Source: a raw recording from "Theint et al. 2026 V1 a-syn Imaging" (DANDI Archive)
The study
Thy1-jRGECO1a mice were injected in primary visual cortex (V1) with alpha-synuclein pre-formed fibrils, which seed aggregates as in Lewy body dementias, or a control solution, then imaged awake through a cranial window over the following months.

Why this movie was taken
It is one of many recordings collected to compare spontaneous and visually evoked activity. This awake, head-fixed mouse faced a black screen 1 month after injection; its treatment is not stated. Two-photon imaging of upper-layer V1. Left: jRGECO1a fluorescence (shown in grey), brighter when neurons and their processes fire; it does not report aggregates. Right: same field, dF/F against each pixel's 30th percentile in this clip, black 0% to white +112%; faint flickering grain is photon noise. Pixels 1.1 µm, each panel about 410 µm wide. The 150 frames are 0.4 s apart (four 10 Hz raw frames averaged), a 1 min excerpt of a 5 min recording. Frames were rigidly aligned (largest shift 9 raw px); motion in depth remains and bleaching is uncorrected. Fixed contrast; orientation may be rotated or mirrored.

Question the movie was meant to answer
Which neurons and processes are spontaneously active without a patterned visual stimulus, how often, and are they active together or separately?

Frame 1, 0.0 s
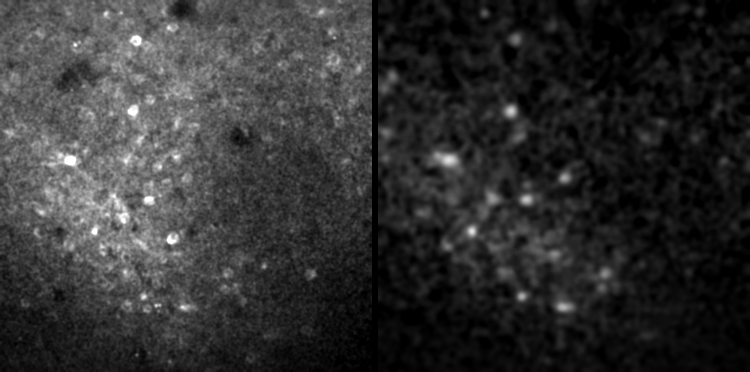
This is a sheet of upper-layer mouse V1 in which Thy1-driven jRGECO1a labels mainly excitatory pyramidal neurons. Spikes open voltage-gated calcium channels, calcium binds the sensor, and fluorescence rises quickly; once spiking stops it halves in roughly 0.1–0.2 s in V1 of Thy1-jRGECO1a mice (PMC6181368, under anaesthesia). Each 0.4 s frame therefore blends nearby spikes and can hold most of a decay. Several somata appear as rings because the sensor is largely kept out of the nucleus. The haze between them is neuropil, the tangle of dendrites and axons, and the dark gaps are probably blood vessels. Before a black screen, the cortex still receives recurrent, thalamic and arousal-related input, and the recording asks which cells that drive recruits, and whether together. Alpha-synuclein seeding could alter this balance, but neither treatment nor aggregates can be read here.

The network is already active as the clip opens. Roughly a dozen compact, soma-sized or smaller sources sit above their own baselines in dF/F, among them a strong cell with an adjoining elongated signal that may be its dendrite. Weaker, diffuse elevation in the surrounding neuropil suggests shared local input. Most of the labelled field is near baseline, although the dim side may simply express or transmit less signal. Co-activity in one frame could be a population event or a small depth shift; the following frames should separate these.

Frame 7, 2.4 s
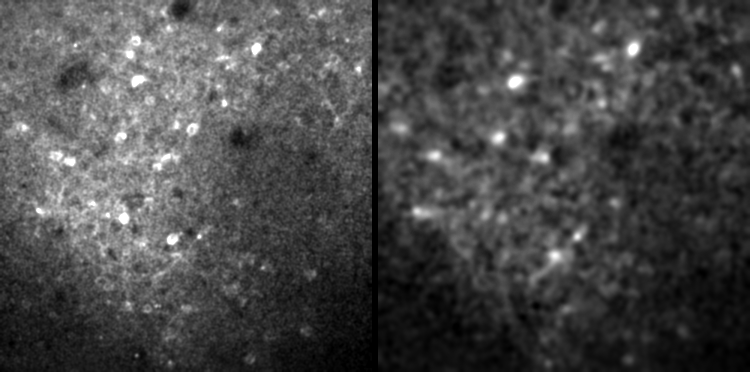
The network first fires cell by cell, then changes abruptly. The strongest early source, a left-side cell, peaks at 0.4 s, falls to less than half by 0.8 s and is close to its surroundings by 1.6 s. Meanwhile a neighbour a little deeper in the bright cluster rises, stays near the top of the scale from 0.8 to 1.6 s, and falls by half at 2.0 s. With a sensor that halves in 0.1–0.2 s, that plateau requires repeated spikes. At 1.6 s neuropil lifts slightly and several other somata, including one near the top and one low in the cluster, flash briefly. By 2.0 s most of the population is quiet.

Within the next 0.4 s the neuropil rises by about a third across most of the labelled field, and a mostly different set of somata lights up along with a thin process, probably a dendrite. Such a shared rise could be arousal- or movement-linked synaptic drive. However, rings and processes absent a frame earlier also appear while some earlier cells vanish, so tissue movement in depth, perhaps as the mouse moved, likely contributes. Individual cells here cannot yet be counted as co-firing.

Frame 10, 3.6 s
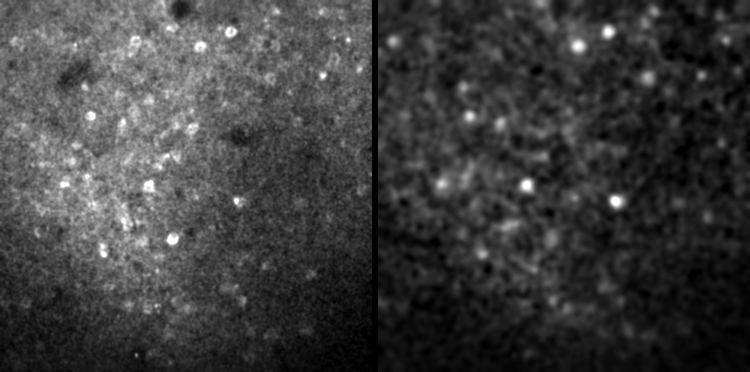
The shared rise peaks and ebbs, and activity passes to a changing set of cells. Neuropil is highest at 2.8 s, drops by more than a third at 3.2 s and then holds to 3.6 s, so the common drive, if neural, lasts over a second. The somata do not follow it together. The strong upper cell holds through 2.8 s, halves by 3.2 s and matches its surroundings by 3.6 s. Two central sources beside the vessel gap peak around 2.8–3.2 s and fade. A cell below and beyond that gap stays at the top of the scale from 2.8 to 3.6 s, consistent with repeated spiking.

Other somata are highest at 3.6 s: one central cell builds unevenly from 2.4 s, and two near the upper edge build from 2.8 s. A rise over about a second could be accelerating firing. However, new rings appear, some resting outlines are lost and the vessel gap flattens, so the tissue is probably also drifting in depth, carrying different somata through focus. One soma in the lower cluster that is always bright rises to about 55%, roughly twice its surroundings, so it may share in the activity too; its resting brightness alone says nothing about firing.

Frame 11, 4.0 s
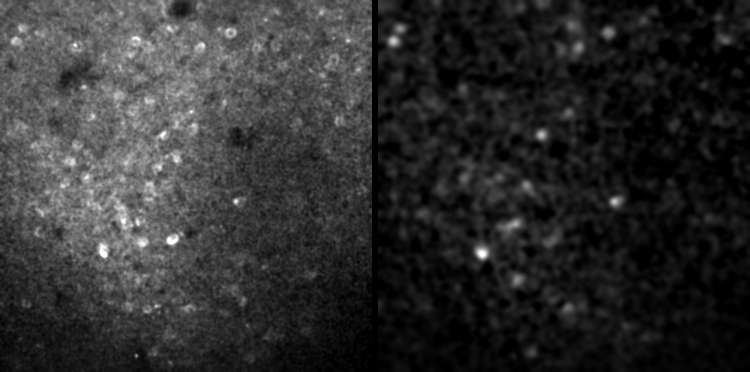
Most of the cells that were bright at 3.6 s weaken together, while a smaller, mostly different set stands out and the neuropil falls by more than half, close to baseline. The central cell that had built up and the two upper-edge cells drop to about half, and the left-hand cell above the central one falls nearly to its surroundings. Losses of this size need no special cause: once spiking stops, this sensor's signal can fall by three quarters or more in 0.4 s. Cells that keep half have probably gone on firing for part of the frame. Even so, several somata lose their resting rings as the vessel gap sharpens again, so the tissue is probably moving back in depth and refocusing may add to some losses.

The cell beyond the vessel gap keeps about three quarters of its signal, as expected if its firing has slowed rather than stopped. A lower cell in the bright cluster, already rising at 3.6 s, becomes the strongest source, and a central cell and a pair near the upper-left corner also brighten. These are candidates for new firing, but refocusing could produce the same rise.

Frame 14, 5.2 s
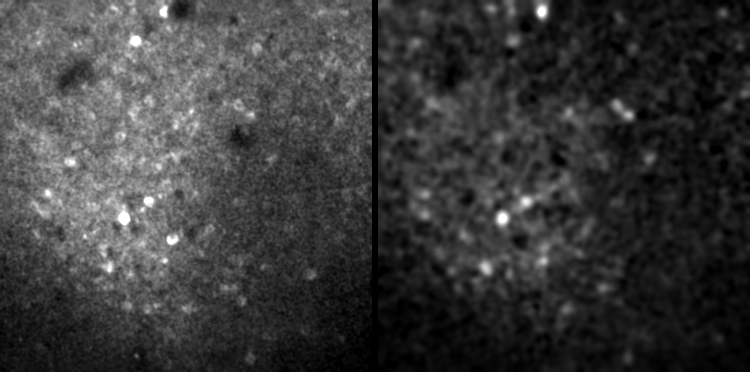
The network falls nearly quiet, then enters a second shared rise in which a few cells probably fire. At 4.4 s neuropil is near baseline and most earlier somata have dimmed; the strong lower-cluster cell loses most of its signal in one frame, as this sensor allows once spiking stops, while the left-hand cell that had faded at 4.0 s briefly returns.

At 4.8 s neuropil rises across the labelled field, and it climbs a little further by 5.2 s. A central-cluster cell, its neighbour and a cell beside the upper vessel brighten in two steps, reaching or nearing the top of the scale at 5.2 s, several times their local neuropil. Selective rises that build in place favour spiking, with at least partial co-activity, and a lower-left cell joins only at 5.2 s. A source at lower right peaks at 4.8 s and fades.

Movement remains a caveat: at 5.2 s the somata look softer and more resting outlines are lost than at 4.8 s. Arousal or locomotion could cause both the input and the movement, and refocusing may account for some weaker sources.

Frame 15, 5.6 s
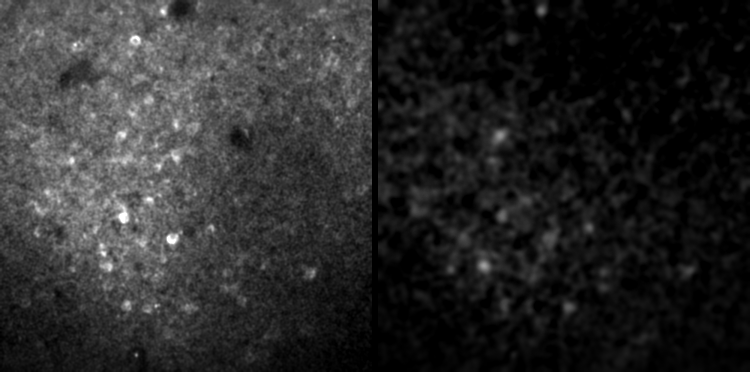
The second shared rise ends, and most of the cells that stood out with it lose more than half their signal within one frame. Neuropil falls to near baseline across the labelled field, most completely toward the upper right, where a paired, process-like source almost vanishes. The strongest central-cluster cell, its neighbour and the cell beside the upper vessel drop from around the top of the scale to about 35–45%, still clearly above their surroundings.

The end of firing explains this well: a signal that halves in 0.1–0.2 s should lose at least this much in 0.4 s. A filled soma near the upper vessel becomes a ring, which a cell with a sensor-free nucleus can also do as its cytoplasm dims. Resting outlines lost at 5.2 s return as well, so some refocusing probably adds to the fall without overturning the spiking interpretation at 5.2 s.

Two cells depart from the common fall. A lower-left cell keeps about three quarters of its signal, and an upper-central cell, already raised at 5.2 s, brightens slightly while the neuropil around it dims. Both may still be firing, the latter separately from the group, though refocusing remains possible.

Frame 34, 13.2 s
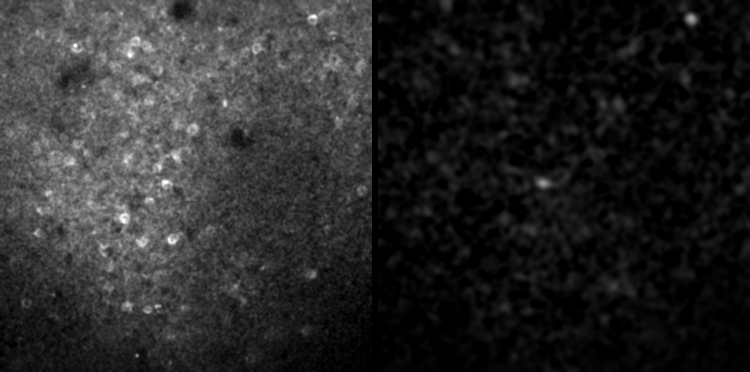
The network settles into a quiet state in which cells become active a few at a time, without another field-wide rise. Neuropil stays near baseline apart from faint fluctuations, and vessel gaps and many ringed somata match better over time, so tissue motion has probably eased and isolated signals are more believable as firing.

A cell below the central vessel gap, weak at 5.6 s, is the most active: it approaches the top of the scale at 6.0 s, dips to about two thirds, rises again at 7.2 s and is near baseline by 8.0 s, which suggests two bursts. An upper-left cell flashes strongly at 7.2 s and more weakly at 9.2 s, and the central-cluster cell active at 5.2 s returns at 8.4–8.8 s. Weaker signals follow in a second upper-left cell at 9.6 s, a left-margin cell at 10.8 s and a right-edge cell at 12.0 s. At 13.2 s a central soma and a distant upper-right soma light together. Faint, thin signals flank the central one, possibly its dendrites. This shared timing could be chance, since neuropil barely rises. Sparse recurrent or thalamic drive probably brings different cells to threshold separately.

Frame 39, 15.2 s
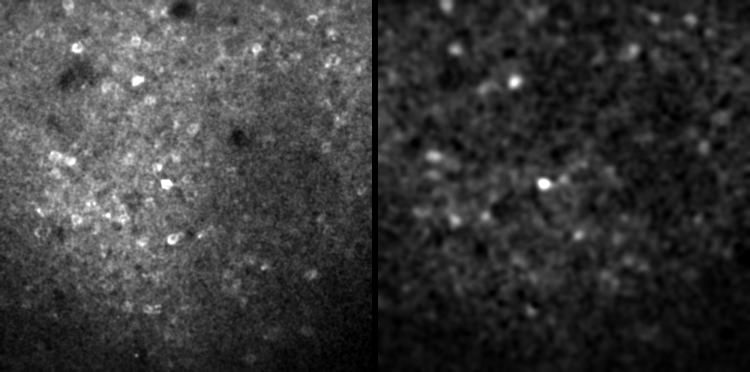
The network goes almost silent, then rebuilds a shared rise in which one central cell fires again. The two somata active at 13.2 s fade, and by 14.0 s neither stands out and neuropil is at its baseline. At 14.8 s neuropil lifts slightly, and the central soma returns weakly along with an upper-left cell and one at the top edge. By 15.2 s neuropil is up across most of the labelled field. The central soma is now the strongest source, and an upper-left cell below the vessel gap, barely raised at 14.8 s, nearly matches it, with several left-side cells weaker.

Common synaptic drive, perhaps arousal-related, probably brings the cells with strongest input to threshold. The central soma is the best case for spiking: it recurs at the same place about 2 s later, with a beaded signal beside it that may be its dendrite. However, a bright ring in the lower cluster vanishes at 15.2 s and new left-side somata appear although the main vessel gaps hold, so some weaker rises may be tissue moving in depth.

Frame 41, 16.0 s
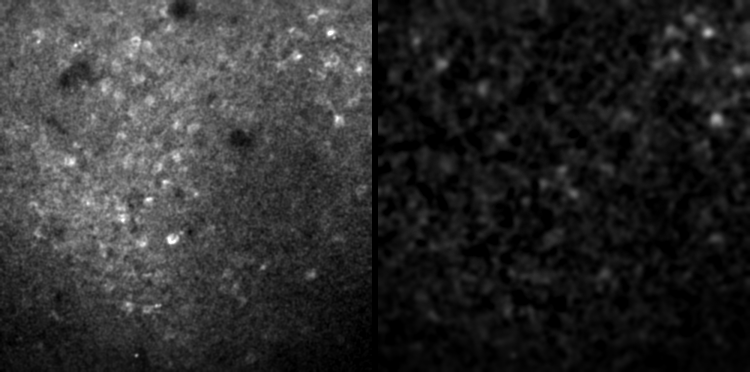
The shared rise ends and the two strongest cells wind down over two frames rather than one. By 15.6 s neuropil has dropped across the labelled field and the weaker left-side somata have almost gone, while the central soma and the upper-left cell keep about two thirds of their signal; by 16.0 s each is a weak remnant. That is slower than the sensor alone, which would lose most of its signal in 0.4 s, so both cells probably went on firing at a falling rate. The left-side cells' one-frame loss is what decay gives when spiking simply stops, although focus could also contribute.

As the rest goes quiet, several somata grouped toward the upper-right corner stand out. Some were already raised at 15.2 s, and most are clearest at 16.0 s. They could be a local group sharing recurrent input that peaks after the rest of the field. The central vessel gap blurs and then sharpens, so a small depth shift or tilt could add to their signal, but most resting somata keep their outlines. The bright lower ringed soma persists with little dF/F.

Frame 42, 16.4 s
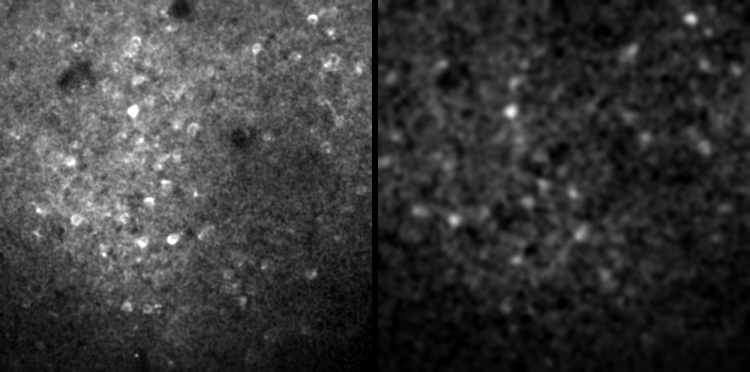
The network enters a third shared rise within 0.4 s, and one upper-left cell probably fires strongly. Neuropil lifts from near baseline across most of the labelled field, consistent with a new wave of common synaptic drive, perhaps arousal-linked. The upper-left soma, unremarkable at 16.0 s, becomes the strongest source, with a faint trail beneath it that may be its dendrite. A lower-left cell jumps, an elongated source beside the persistent bright soma also rises, and several central cells brighten more modestly, among them the central soma that led at 15.2 s.

Tissue movement is a weaker explanation here than in the first rise: the central vessel gap softens, but nearly all resting somata keep their outlines. That makes joint recruitment of a scattered group more believable. In the upper-right corner most of the 16.0 s sources fade, while one of them roughly doubles and shows as a crisp ring. Cells sharing local input need not peak together, so the group idea survives, though a slight tilt cannot be excluded. The upper-left cell is the best spiking candidate, but its decay must confirm it.

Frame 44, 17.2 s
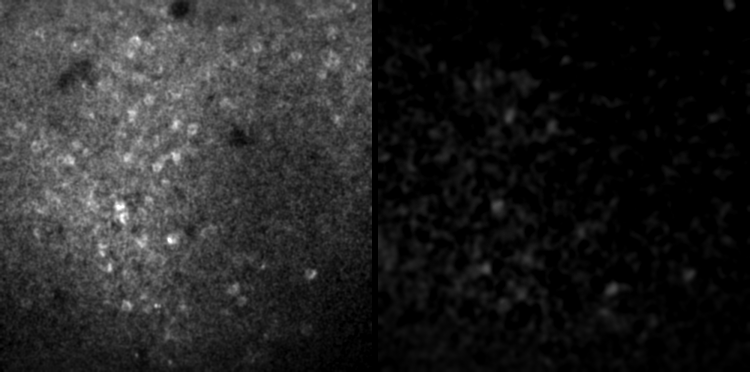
The third shared rise collapses over two frames, and the upper-left cell winds down as its firing tapers off. The neuropil falls partway by 16.8 s and by 17.2 s lies at or below baseline, most completely toward the right, so any common drive has probably ended. The upper-left soma drops to about 60% of its signal, then to a weak remnant at the same place. Sensor decay alone would have removed most of the signal by 16.8 s, so the cell probably kept spiking for part of that time. The faint trail beneath it becomes a short, displaced streak and then disappears, leaving its dendritic identity uncertain.

The other risers end sooner or more completely. The lower-left cell falls nearly to its surroundings within one frame, as a cell that simply stopped would, and the upper-right soma halves, then reaches baseline. Both fit firing, although with so few frames a focus change cannot be ruled out. One low cell, visible as a ring throughout, peaks only at 16.8 s while the neuropil falls, so it may have fired separately. At 17.2 s a bright central-cluster pair shows little dF/F.

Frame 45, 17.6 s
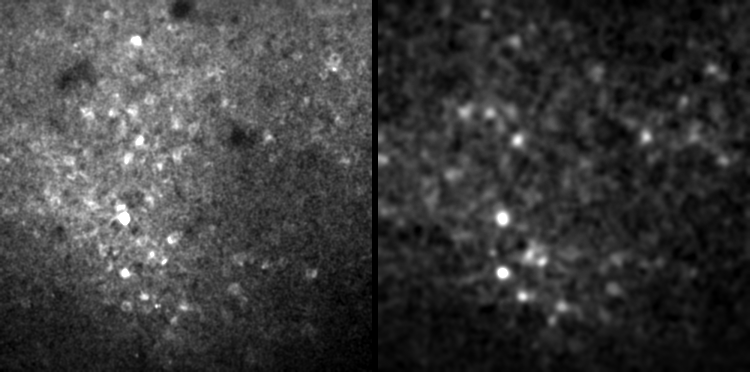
The network swings from near silence into a fourth shared rise, about 1.2 s after the third. Neuropil lifts across most of the labelled field within 0.4 s, consistent with another wave of recurrent or arousal-linked input, and a different set of cells stands out from the one led by the upper-left cell at 16.4 s.

The best candidate for strong spiking is the lower member of the bright central-cluster pair. Its soma was already in focus at 17.2 s with little dF/F and now reaches the top of the scale, while its partner's weak signal does not grow. This selectivity argues against focus alone.

A lower soma rises as strongly, and an upper-central cell, a low cluster and a cell beyond the central vessel gap also brighten. Most had no clear outline before, and several rings at upper centre and lower left vanish although the main vessel gaps hold. Tissue moving in depth therefore probably contributes, so how many cells co-fire is unsettled.

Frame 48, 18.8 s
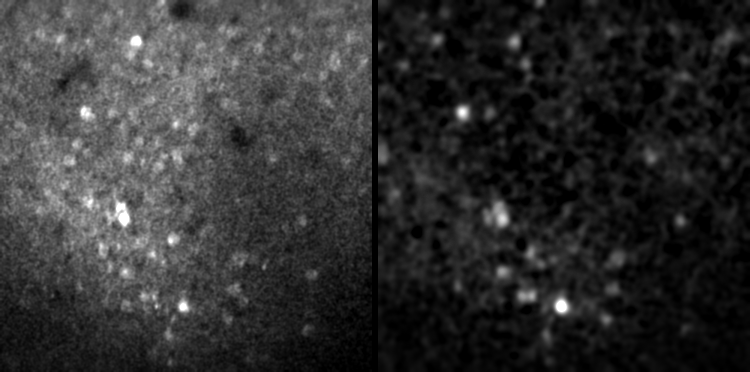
The fourth shared rise dips, rebounds and collapses, while a few cells follow their own time courses. Neuropil eases at 18.0 s, rises higher at 18.4 s across the labelled field, then falls by more than half at 18.8 s, so any common drive comes in brief pulses.

The lower soma stays at the top of the scale from 17.6 to 18.4 s, through the dip, and then falls to about 65%. Holding a plateau with so fast a sensor means repeated spiking. A neighbour low in the cluster follows nearly the same course. The low cell at the cluster's far edge nears the top of the scale by 18.0 s and is still there, as the strongest source, at 18.8 s when the neuropil empties, so it probably fires on; a faint process beneath it may be its dendrite. Another upper-left soma, separate from the one active at 16.4 s, peaks at 18.4 s and keeps most of its signal. The central-pair cell never goes quiet: it dips to about 70% at 18.0 s, recovers, and eases again at 18.8 s.

Many resting outlines change by 18.8 s, more than in the earlier rises, so depth movement probably shapes these fluctuations too.

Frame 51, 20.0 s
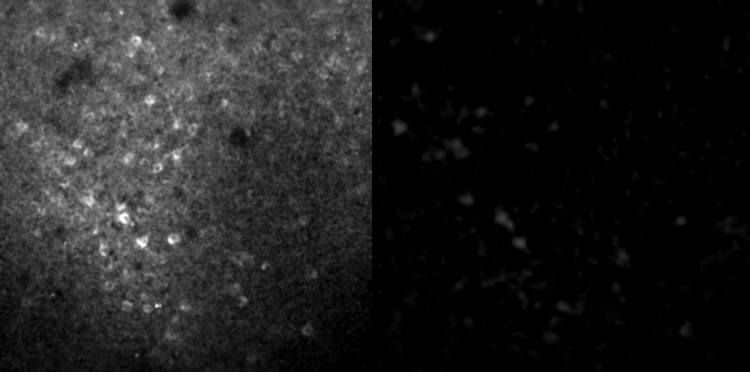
The network winds down into its deepest quiet so far, after a last selective burst. At 19.2 s the central-pair cell is again the strongest source and a soma to its left jumps, although neuropil keeps falling. The pair cell keeps about three quarters of its signal at 19.6 s and a weak remnant at 20.0 s. That decline is slower than sensor decay alone, so its firing probably tapered off after the shared input had gone. The low far-edge cell and the upper-left soma also step down in place over successive frames, supporting spiking in both.

The image at 19.2 s is still softened, with many resting outlines altered, so refocusing may help the left soma appear. By 19.6 s the structure has settled, and at 20.0 s crisp rings replace several filled somata, with one just below the pair bright but showing little dF/F. The quiet state is therefore probably the usual imaging plane, and returning to it may hasten some of these declines. By 20.0 s neuropil lies at or below its resting level across the field.

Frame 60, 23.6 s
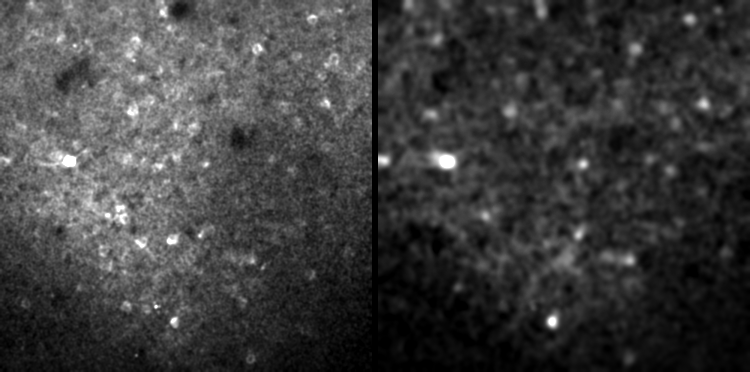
The network stays quiet, fires selectively, and then enters a fifth shared rise led by a few cells. After near silence at 20.8 s, neuropil lifts slightly at 21.2 s and a central-cluster cell, apparently the lower member of the pair, brightens strongly. Its soma was already in focus, and it eases at 21.6 s and falls to about a third from 22.0 s. That is too slow for sensor decay alone, so it probably fired again and kept firing at a lower rate. A low cell flares at 21.6 s and again, weakly, at 22.8 s.

By 23.2 s that low cell and a left-side cell are strong while neuropil is only modestly up. At 23.6 s neuropil rises across the field and the left cell saturates, with a thin process, probably a dendrite, reaching toward the left margin. Its soma was visible beforehand, and its two-step climb suggests continued spiking. Strongly driven cells may reach threshold before the shared input peaks.

Fresh rings toward the upper right and the pair's broken outline suggest some renewed depth movement, so the weaker new sources remain uncertain.

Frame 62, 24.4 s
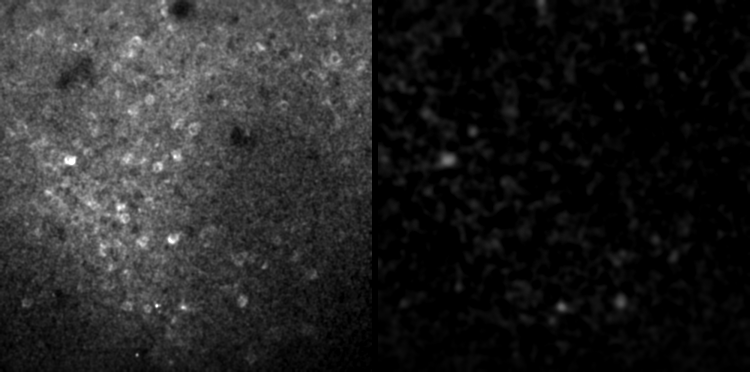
The fifth shared rise collapses over two frames, and the left-side cell that helped lead it outlasts the rest. Neuropil falls partway by 24.0 s and to about baseline across the field by 24.4 s, so any common drive lasted about a second. The left cell is still at the top of the scale at 24.0 s and about half as bright in dF/F at 24.4 s, in place and with its outline sharp, while the neuropil around it is silent. The sensor alone would have decayed further, so the cell probably kept spiking beyond the shared input. Its thin process dims first, already by 24.0 s; thin dendrites can clear calcium faster than a soma, but a focus shift or the falling neuropil could also hide it.

The low cell keeps about two thirds of its signal at 24.0 s and is near baseline by 24.4 s. That two-step fall in one place also fits firing that tapers off, although its outline fades with it. Crisp rings return across the field, as in the earlier quiet state, so any movement has probably eased. Two faint low sources at 24.4 s, one on a newly sharp ring, may be only refocusing.

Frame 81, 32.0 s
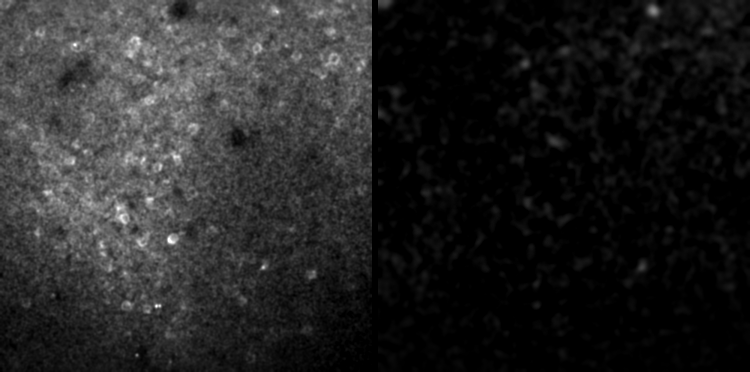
The network returns to its sparse state, with single cells active from moment to moment and no strong field-wide rise. The left-side cell finishes clearing its calcium: its dF/F steps down to nothing by 25.6 s, yet its resting ring remains in focus, which strengthens the reading that it fired. At 25.2 s one cell near the upper edge flashes alone to the top of the scale and has lost most of its signal a frame later, a brief burst recruited without any rise in neuropil.

Two lower-left somata brighten modestly at 26.8 s and are back near baseline by 28.0 s. A left-side cell fires at 28.8 s and fades over the next second. Neuropil lifts slightly at 29.6–30.0 s, and an upper-edge cell and a low cell both peak at 30.0 s, with an upper-right source strongest just before. Because the vessel gaps and rings stay matched, this lift may be weak shared synaptic input rather than tissue movement. A small central source appears at 28.0 and 29.6 s. By 32.0 s the lift has subsided, leaving one distinct upper-edge source. Common drive is low here, but individual cells can still fire strongly.

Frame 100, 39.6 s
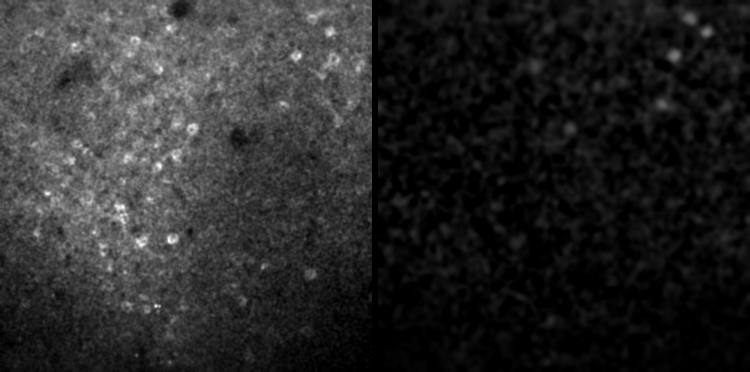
The network stays sparse for several seconds, with cells brightening weakly and mostly separately, until a small upper-right group brightens together. Neuropil rises slightly at 32.4–33.2 s, mainly at lower left and upper right, but recruits no strong cells. An upper-left soma is raised at 34.4 s, peaks at 35.2 s and returns at 38.0–38.4 s, and a lower-right ringed soma is raised at 33.2 and 36.0 s. Such recurrence suggests cells repeatedly reaching threshold, although the lower-right ring also becomes clearer when its signal rises, so focus may contribute. A central-cluster cell stands out at 34.0–34.4 s, and a cell near the top gives the strongest response of the interval at 36.8 s, fading over two frames.

By 39.6 s four upper-right somata and a central cell brighten while neuropil lifts modestly. Two of the upper-right cells already had faint outlines, the same corner brightened together at 16.0 s, and resting somata elsewhere barely change. Shared local input is therefore the likelier explanation, with a slight tilt of the tissue a weaker alternative; their decay should help decide.

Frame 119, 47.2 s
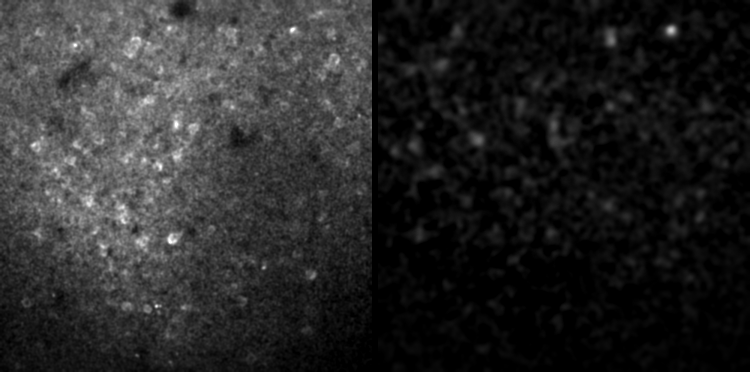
The network is sparse but not weak: a few cells fire strongly in brief, mostly upper-right episodes. The activity seen at 39.6 s grows rather than ending. One upper-right soma climbs until 40.4 s and halves by 40.8 s, another peaks at 40.0 s, and a cell beside the central vessel gap joins at 40.4 s, while neuropil lifts only modestly. At 41.6 s three other cells toward the upper-right edge flash together, one with a thin process that is probably a dendrite, and fade within a frame or two. Resting outlines hold throughout, so shared local input fits better than a tilt of the corner, though so few cells could coincide by chance.

Elsewhere, single sources appear below the central vessel gap at 40.8 s, in the central cluster at 42.8 s and at the left margin at 43.2 s, then fade. The soma that peaked at 40.4 s brightens again, alone, at 46.0 s while neuropil is near its lowest, which favours repeated firing in this cell. At 47.2 s a compact upper-right source leads, an upper-central source seen at 44.8 s returns, and neuropil rises slightly across the upper and left field, perhaps from weak shared input.

